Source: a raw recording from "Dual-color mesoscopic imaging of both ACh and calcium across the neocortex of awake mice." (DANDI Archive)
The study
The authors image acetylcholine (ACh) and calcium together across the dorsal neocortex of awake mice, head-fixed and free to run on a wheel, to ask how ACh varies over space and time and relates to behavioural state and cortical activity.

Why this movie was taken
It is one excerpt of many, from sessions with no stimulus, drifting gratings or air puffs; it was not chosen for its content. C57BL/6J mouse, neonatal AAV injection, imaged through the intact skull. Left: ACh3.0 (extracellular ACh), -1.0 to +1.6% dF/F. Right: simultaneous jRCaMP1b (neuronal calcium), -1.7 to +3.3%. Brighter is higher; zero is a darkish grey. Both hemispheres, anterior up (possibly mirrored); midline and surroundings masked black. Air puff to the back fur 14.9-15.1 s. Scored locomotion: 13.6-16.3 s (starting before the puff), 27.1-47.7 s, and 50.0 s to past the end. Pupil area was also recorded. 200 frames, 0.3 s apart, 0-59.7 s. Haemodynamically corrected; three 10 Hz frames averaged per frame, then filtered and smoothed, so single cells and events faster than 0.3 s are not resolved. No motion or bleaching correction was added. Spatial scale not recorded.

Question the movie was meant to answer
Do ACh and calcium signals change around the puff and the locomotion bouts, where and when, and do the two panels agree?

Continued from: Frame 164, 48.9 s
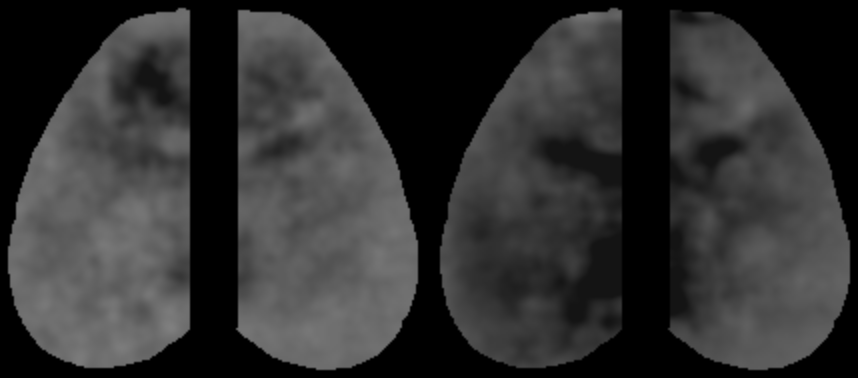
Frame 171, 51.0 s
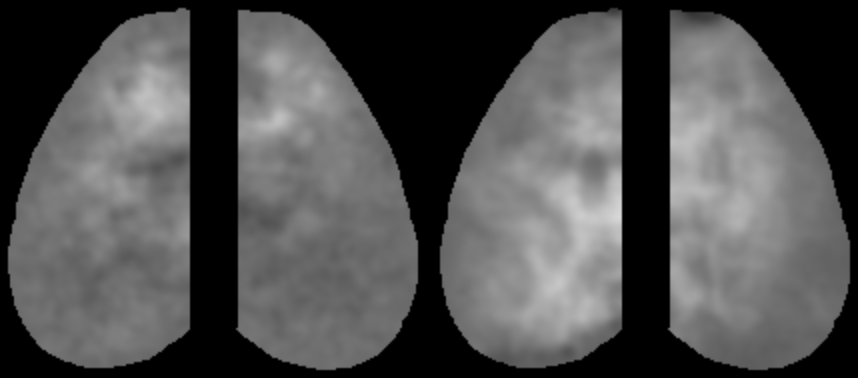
The third bout begins as the second did: cholinergic axons probably pause frontally, then release ACh, and neurons follow. From 49.2 to 50.1 s medial frontal ACh is at or near the display floor on both sides and cortex behind it also falls, sparing the posterior pole. By 50.4 s, about 0.4 s into scored locomotion, ACh is back near baseline almost everywhere. It peaks in medial frontal cortex on both sides at 50.7 s and stays there, more weakly elsewhere than at the first onset. The wheel has hardly moved by now, so this release accompanies the start of movement rather than speed.

The calcium trough eases slightly by 49.5 s, holds until 50.1 s, and lingers at the posterior midline at 50.4 s. Between 50.7 and 51.0 s medial and posterior neurons become strongly active on both sides, now reaching frontal cortex. Running-related drive, possibly aided by ACh, could explain this, but jRCaMP1b's slower rise may exaggerate the lag, and the one-step jump may include motion. The panels agree on direction, while their peaks differ: frontal for ACh, more posterior for calcium.

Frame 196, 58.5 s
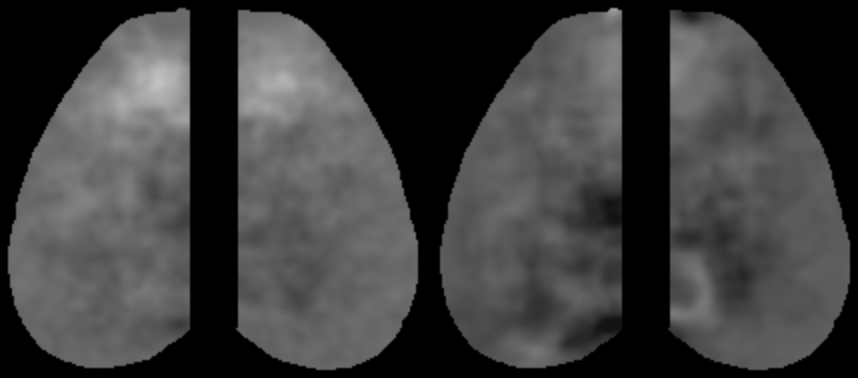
Once running is under way, cortical ACh and neuronal activity part mainly in frontal cortex; behind it they still vary loosely together, but ACh changes are small. The onset ACh surge fades by 51.6–53.4 s, so the third bout, like the second, does not keep release high. Calcium stays high until 52.2 s and dips at 53.1 s. At 54.6 s neurons in medial and posterior cortex become strongly active on both sides, widest in the usual hemisphere, while ACh is only modestly above baseline. Retrosplenial and visual or sensorimotor input during a change in running could drive this without a large ACh burst, though the simultaneous anterior-edge reversal suggests movement contributed.

Calcium is near baseline by 55.5–56.1 s and recovers at 57.0–57.3 s. From 57.6 s cholinergic axons probably release ACh again, mainly in medial frontal cortex of both hemispheres and still raised at 58.5 s, while calcium falls steeply behind it, beside the midline. Frontal calcium is then near baseline. The wheel slows somewhat over these last seconds but locomotion is still scored, so stopping is not needed for such a trough; sharp edges and a ring-like spared patch near the posterior midline suggest blood-volume residue. The panels agree only weakly.

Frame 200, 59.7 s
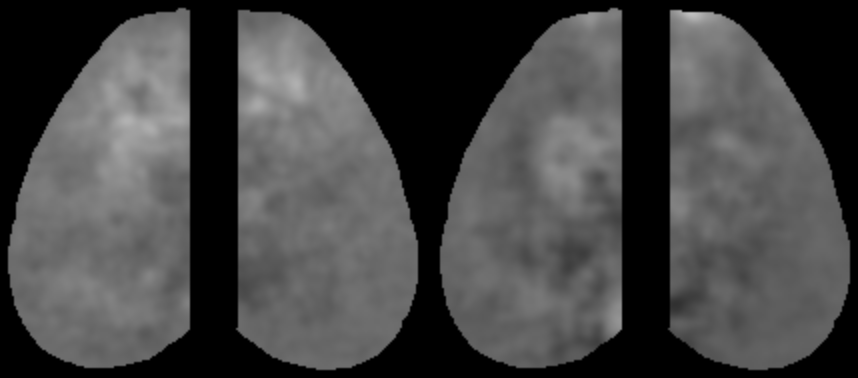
With locomotion still scored, the medial calcium trough lifts within about 0.6 s without a broad ACh surge. Neurons behind the frontal areas become modestly active on both sides by 59.1 s, then more so in one hemisphere by 59.4 s, where a patch persists at 59.7 s; small posterior-medial dips remain or return. Sensorimotor drive probably resumes, but the ring-like patch vanishes as quickly and the anterior edge reverses again, so motion or blood-volume residue probably deepened the 58.5 s trough.

Cholinergic axons keep frontal tone modestly raised as its peak weakens. In the more active hemisphere, ACh extends back to overlap the calcium patch by 59.7 s, after calcium rose, so that ACh is unlikely to have triggered it. A matching dip beside the opposite midline in both signals at 59.4 s suggests shared residue.

Across this excerpt, the largest ACh surge marks the first running onset and smaller ones the next two; calcium rises with or shortly after ACh, mainly behind frontal cortex. Neither stays high during running, and no separate puff response can be isolated.

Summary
Basal forebrain cholinergic axons release ACh across the cortex, where it alters the excitability of neurons whose calcium activity is imaged alongside. In this mouse, ACh fluctuated before any scored running, with brief bilateral rises, the largest at 6.0, 8.1 and 11.4 s; the last vanished within 0.3 s, so motion or haemodynamic residue may have inflated it. At each running onset, medial frontal ACh was low (by 13.2, 26.4 and 49.2–50.1 s), then surged with ACh in cortex behind it (14.1, 26.7–27.3 and 50.4–51.0 s), most strongly at the first, slow bout. Neurons in medial and posterior cortex became active in the same step or shortly after (14.1–14.4, 27.3 and 51.0 s). The surges faded within seconds while locomotion continued. Calcium also fell into medial troughs, the deepest at 17.4–19.2, 25.8–26.4, 45.6–45.9 and 48.6–50.1 s, the last two as the mouse slowed and stopped. Frontal ACh outlasted the first bout (16.8–19.2 s), and a broad ACh and calcium recovery followed at 19.5–19.8 s, but frontal ACh was low after the second (47.7 s). Three-second averages of ACh followed neither wheel speed nor pupil area, which was largest at 33–36 s with ACh near baseline. ACh here therefore probably marks transitions better than sustained running or arousal, although in other work cholinergic axons in visual cortex stay active through a run (PMC11281783) and baseline correction could hide a slow component.

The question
Partly answered. Both signals rise around all three running onsets (14.1–14.4, 26.7–27.3 and 50.4–51.0 s). ACh is broad with a frontal emphasis; calcium rises mainly behind frontal cortex and more in one hemisphere. Neither stays high during running (34.8, 42.3 and 58.5 s). Averaged over a hemisphere, the panels rise and fall together moderately (correlation about 0.6, with no lag resolved at 0.3 s), but they often diverge in place and sometimes in sign (25.2 and 48.9 s). Shared movement or blood-volume signal could contribute to that correlation. A puff response cannot be isolated: locomotion began 1.3 s earlier, ACh was already declining by 15.0 s, and the calcium rebound (15.6–16.2 s) overlaps locomotion. In two other mice puffed at rest, both signals rose broadly in the frame of the puff; neither does so here. Spontaneous swings, few bouts, and possible motion and blood-volume residue limit confidence.

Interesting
1. Medial frontal ACh is low before each onset surge, and also before the 11.4 s burst without running. Before the first bout this is mostly low resting tone; before the others it falls to the floor within a second or so. In two other recordings of this mouse, frontal ACh was low before runs that followed rest but not before all later runs, so a pause is not required. Aligning many onsets, imaging an ACh-insensitive sensor and recording frontal cholinergic axons would separate resting tone, a true pause and blood volume.

2. As the first scored bout ends (16.8 s), frontolateral neurons stay active on both sides while frontal ACh is high, more in one hemisphere. This could be orofacial or stopping-related motor activity, though the wheel kept turning slowly. Confidence is low, because the second stop did not repeat it. Face video, many stops and local muscarinic blockade would test it.

3. Calcium swings are usually larger in one hemisphere, while lateral cortex opposite stays near baseline (16.8, 42.3 and 48.9 s). The two hemispheres rise and fall together (correlation 0.95), with the weaker at about 0.7 of the stronger, and the same side is weaker in two other recordings of this mouse. Unequal indicator expression or optical access is therefore likelier than lateralised activity. Comparing baseline fluorescence with histology across mice, and bilateral electrode recordings, would decide.

